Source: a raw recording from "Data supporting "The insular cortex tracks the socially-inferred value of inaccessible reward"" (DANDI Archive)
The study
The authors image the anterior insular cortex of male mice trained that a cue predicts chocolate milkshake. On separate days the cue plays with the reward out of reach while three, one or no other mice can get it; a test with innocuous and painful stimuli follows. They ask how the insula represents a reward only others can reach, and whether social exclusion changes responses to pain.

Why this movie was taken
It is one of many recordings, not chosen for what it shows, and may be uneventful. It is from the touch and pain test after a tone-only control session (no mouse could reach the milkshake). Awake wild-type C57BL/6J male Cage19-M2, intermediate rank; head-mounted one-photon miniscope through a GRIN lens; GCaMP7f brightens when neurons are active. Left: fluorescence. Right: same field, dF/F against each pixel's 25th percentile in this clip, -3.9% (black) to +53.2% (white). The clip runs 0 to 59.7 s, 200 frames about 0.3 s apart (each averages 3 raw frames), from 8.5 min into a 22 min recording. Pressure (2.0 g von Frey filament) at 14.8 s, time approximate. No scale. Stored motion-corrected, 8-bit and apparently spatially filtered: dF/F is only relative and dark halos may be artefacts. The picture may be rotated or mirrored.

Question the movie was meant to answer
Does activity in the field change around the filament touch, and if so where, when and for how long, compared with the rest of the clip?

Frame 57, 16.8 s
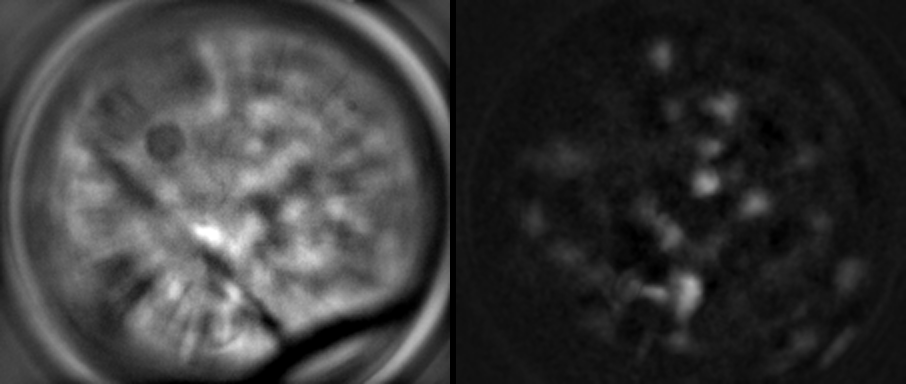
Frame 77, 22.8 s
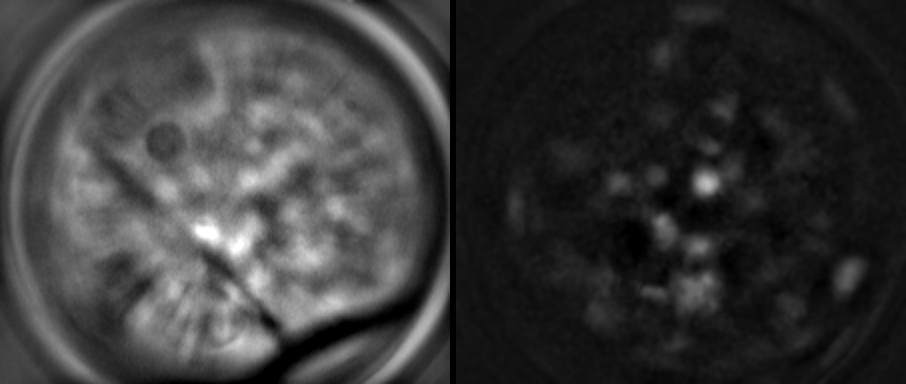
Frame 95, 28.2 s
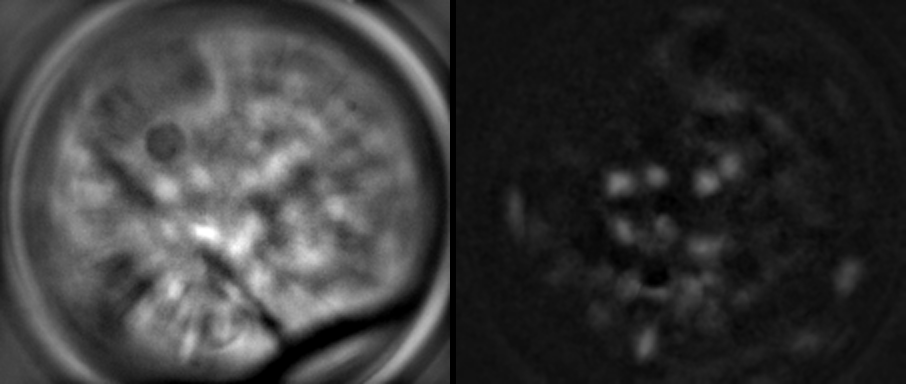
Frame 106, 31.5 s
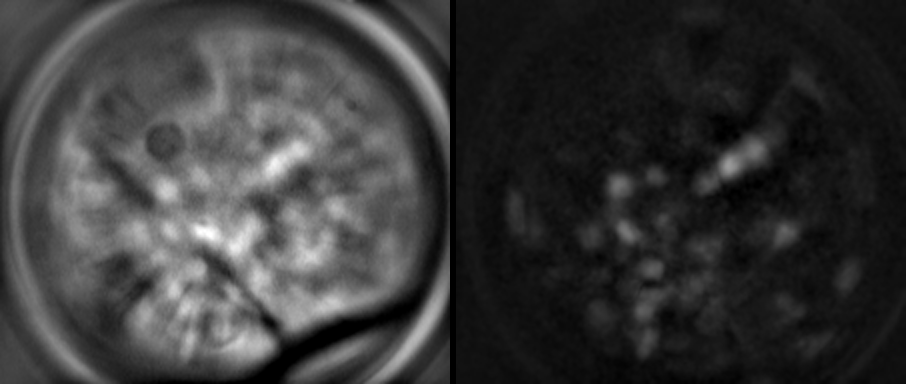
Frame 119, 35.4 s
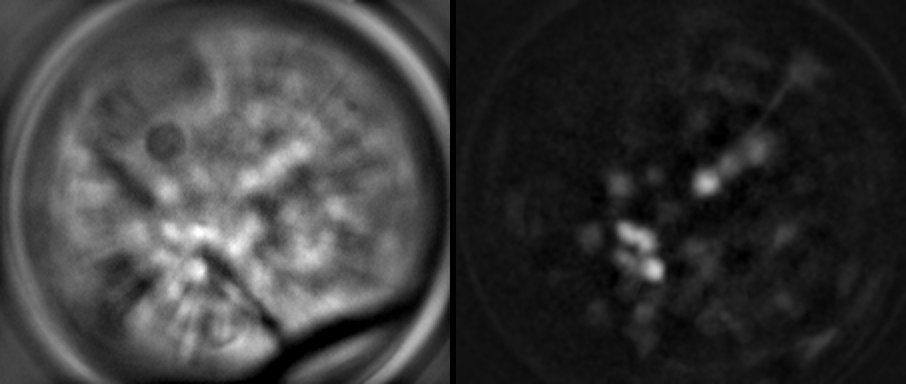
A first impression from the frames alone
Fine processes seen in three separate events run nearly parallel, roughly at right angles to the thin vessel. Seen: the process at 15.3 s, the line beyond the row at about 34-37 s and the process of the neuron at 42-46 s share nearly the same oblique direction. In the two cases with a clear soma, the process leaves on the same side, toward the thin vessel. Relative to the lens centre the three are not all radial or all tangential, so simple lens smear explains them poorly. Established: the insula lies on the lateral side of the brain, so its pyramidal apical dendrites run roughly horizontally, and a vertically implanted lens could image them lengthwise. Inference: these are apical dendrites in the imaging plane, which would reveal the direction of the brain surface and allow soma and dendrite to be compared in an awake mouse. Three examples could align by chance.

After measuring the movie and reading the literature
Parallel fine branches of insula neurons light up
In one mouse, five thin or faint branches of insula neurons, seen on two days, brighten with their cell bodies and point in nearly the same direction, but a count of all central cells found that shared direction in only one of the two recordings, so a common tissue direction is suggested, not proven.

What is untested comes first. Calling these processes apical, or their axis the direction of the pia, needs histology and field orientation, which are not available. In this movie a test of all 21 central cells found no common axis (R 0.16, p 0.59).

What is seen: thin processes of single neurons. The clearest belongs to a cell that fires once, at about 42-46 s. A line leaves it toward the lower left and rises with it along its whole length (r=0.69; 0.50-0.64 in three segments). Of 60 directions around that cell, this one ranks first. The line beyond the row of three is 3.5 px wide. It follows a blurred body at its outer end (r=0.72) more than the row (0.08-0.32), although its direction ranks second of 60 there. The 15.3 s example is a broad band, first of 60, but with poor contrast at the cell's other transients.

The three axes are 46, 54.5 and 48 deg, roughly perpendicular to the thin vessel. The argument against lens smear fails for two of three: one is 4.5 deg from radial, another 3.6 deg from tangential. Across six movies 490 of 555 outer-field lines are radial or tangential, as GRIN astigmatism predicts.

The same mouse on another day gives the best support. Two lines lie at 54.3 and 55.5 deg, each tied to a cell at its upper right; one is 59 deg off radial. Without hand-picking, 16 of 24 central cells there have their best direction within 20 deg of 52 deg (R 0.67), above all 60 time-shifted and all 60 swapped-cell controls. Against this, only 3 cells pass a stricter threshold, the axis is two-sided rather than one-sided, 12 of 24 random points lean the same way, and a merged line census finds no axis in either movie. Blur or residual motion specific to this recording is therefore not excluded. Two other mice have marginal axes, at 138 and 64 deg.

The best reading is that five named lines in one mouse are real processes, probably dendrites near focus; a shared tissue axis is about even odds. Frame averaging cannot draw such lines, but depth projection can mis-assign them. Nothing links them to the touch: the 15 s cell also fires at about 8 and 56 s.

The source text retrieved does not mention processes. In-plane apical dendrites are already exploited in retrosplenial cortex by two-photon miniscope. What remains new is a one-photon insular example in one animal: a lead, not a finding.

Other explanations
1. GRIN astigmatism draws or selects radial and tangential lines. As a contributor about 85%; as sole cause about 15%. For: of 555 outer-field line detections in six movies, 255 lie within 30 deg of radial, 235 of tangential and 65 between (one third each expected); it can account for the directions of E1, E2 and 705 A. Against: main E3 and 705 B (59 deg off radial).

2. Chance alignment of a few hand-picked processes, including basal dendrites or axons. About 30%. For: negative main test and merged census; other detected shapes point elsewhere (75 deg near (121,34), 127 deg near (131,152)). Against: the 705 cell-wide test.

3. Anisotropic blur, background or residual motion specific to this mouse or session. About 20% for the 705 cell-wide axis. For: that axis is two-sided, and random 705 points lean the same way (12 of 24). Against: time-shift and swapped-soma controls do not reproduce it. It would not by itself make a line 3.5 px wide.

4. A filter or sensor axis shared by all movies. About 5%. Against: cell-wide axes differ (705 55 deg, 709 138 deg, 726 64 deg; the last two marginal, null p 0.03-0.05), though 726 lies near 705.

5. Vessel-edge motion or static streak. About 3%: lines follow cell transients.

6. Touch-evoked signal. Not supported: E1's cell also fires at about 8 and 56 s, and E2 and E3 come 20-30 s later.

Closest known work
Nearest opened: PMC12318034 (UCLA 2P Miniscope; opened). In mouse retrosplenial cortex the medial position turns the layers so apical dendrites share the imaging plane with cell bodies, and both were recorded in freely moving mice. Same geometric idea and use. Differs: two-photon, cranial window, medial cortex. It also says one-photon miniscopes are largely limited to somas. Left as new here: soma-linked processes visible one-photon through a GRIN lens in insula, in one mouse; no anatomy.

PMC10838304 (opened): GRIN astigmatism grows with radius and cuts off-axis contrast of dendrites; explains the radial/tangential bias.

PMC12048154 (opened): strong astigmatism and distorted point spread in lateral parts of uncorrected long GRIN lenses.

PMC7384547 (opened): CNMF-E footprint curation; searches for dendrite, neurite and elongat gave no match.

PMC9588025 and PMC6974354 (not opened, abstracts only): GRIN-prism deep imaging; soma-trunk-tuft coupling in awake V1.

Searches covered titles and abstracts only.

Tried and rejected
- First line census: dominated by soma-sized blobs and the lens rim.
- Narrow-line census: a central axis at about 50-65 deg in main and 705 (p<=0.005) vanished once repeated detections of one process were merged. Rejected as evidence.
- Cell-wide test: run after the first draft; negative in main, positive in 705, marginal in 709 (p 0.03-0.05) and 726 (p 0.03-0.05), not significant in 712 and 718 (Rayleigh only).
- Registration of main to 705: best 0.32 at 32 deg rotation against a median 0.22; static fields look different. Same cells or field rotation between sessions cannot be settled.
- 705 'A upper' (70 deg, r=-0.10) and 'C' (15.7 deg, residual 2.57, r=-0.19) failed the line or soma test and were not counted; they do not share the axis.
- Raw line-soma correlations were confounded by slow neighbours; derivatives used instead.
- Processing as cause: each frame averages 3 raw frames, the display baseline is per pixel, and event images average several frames. These cannot draw an oblique line locked to one cell. The authors' spatial filter can add dark halos that sharpen edges, and one-photon images project depth, so a line may overlie a cell without belonging to it. The 60 s excerpt gives few events per cell. I measured the fluorescence panel, not dF/F.
- Not run: full recordings, histology.

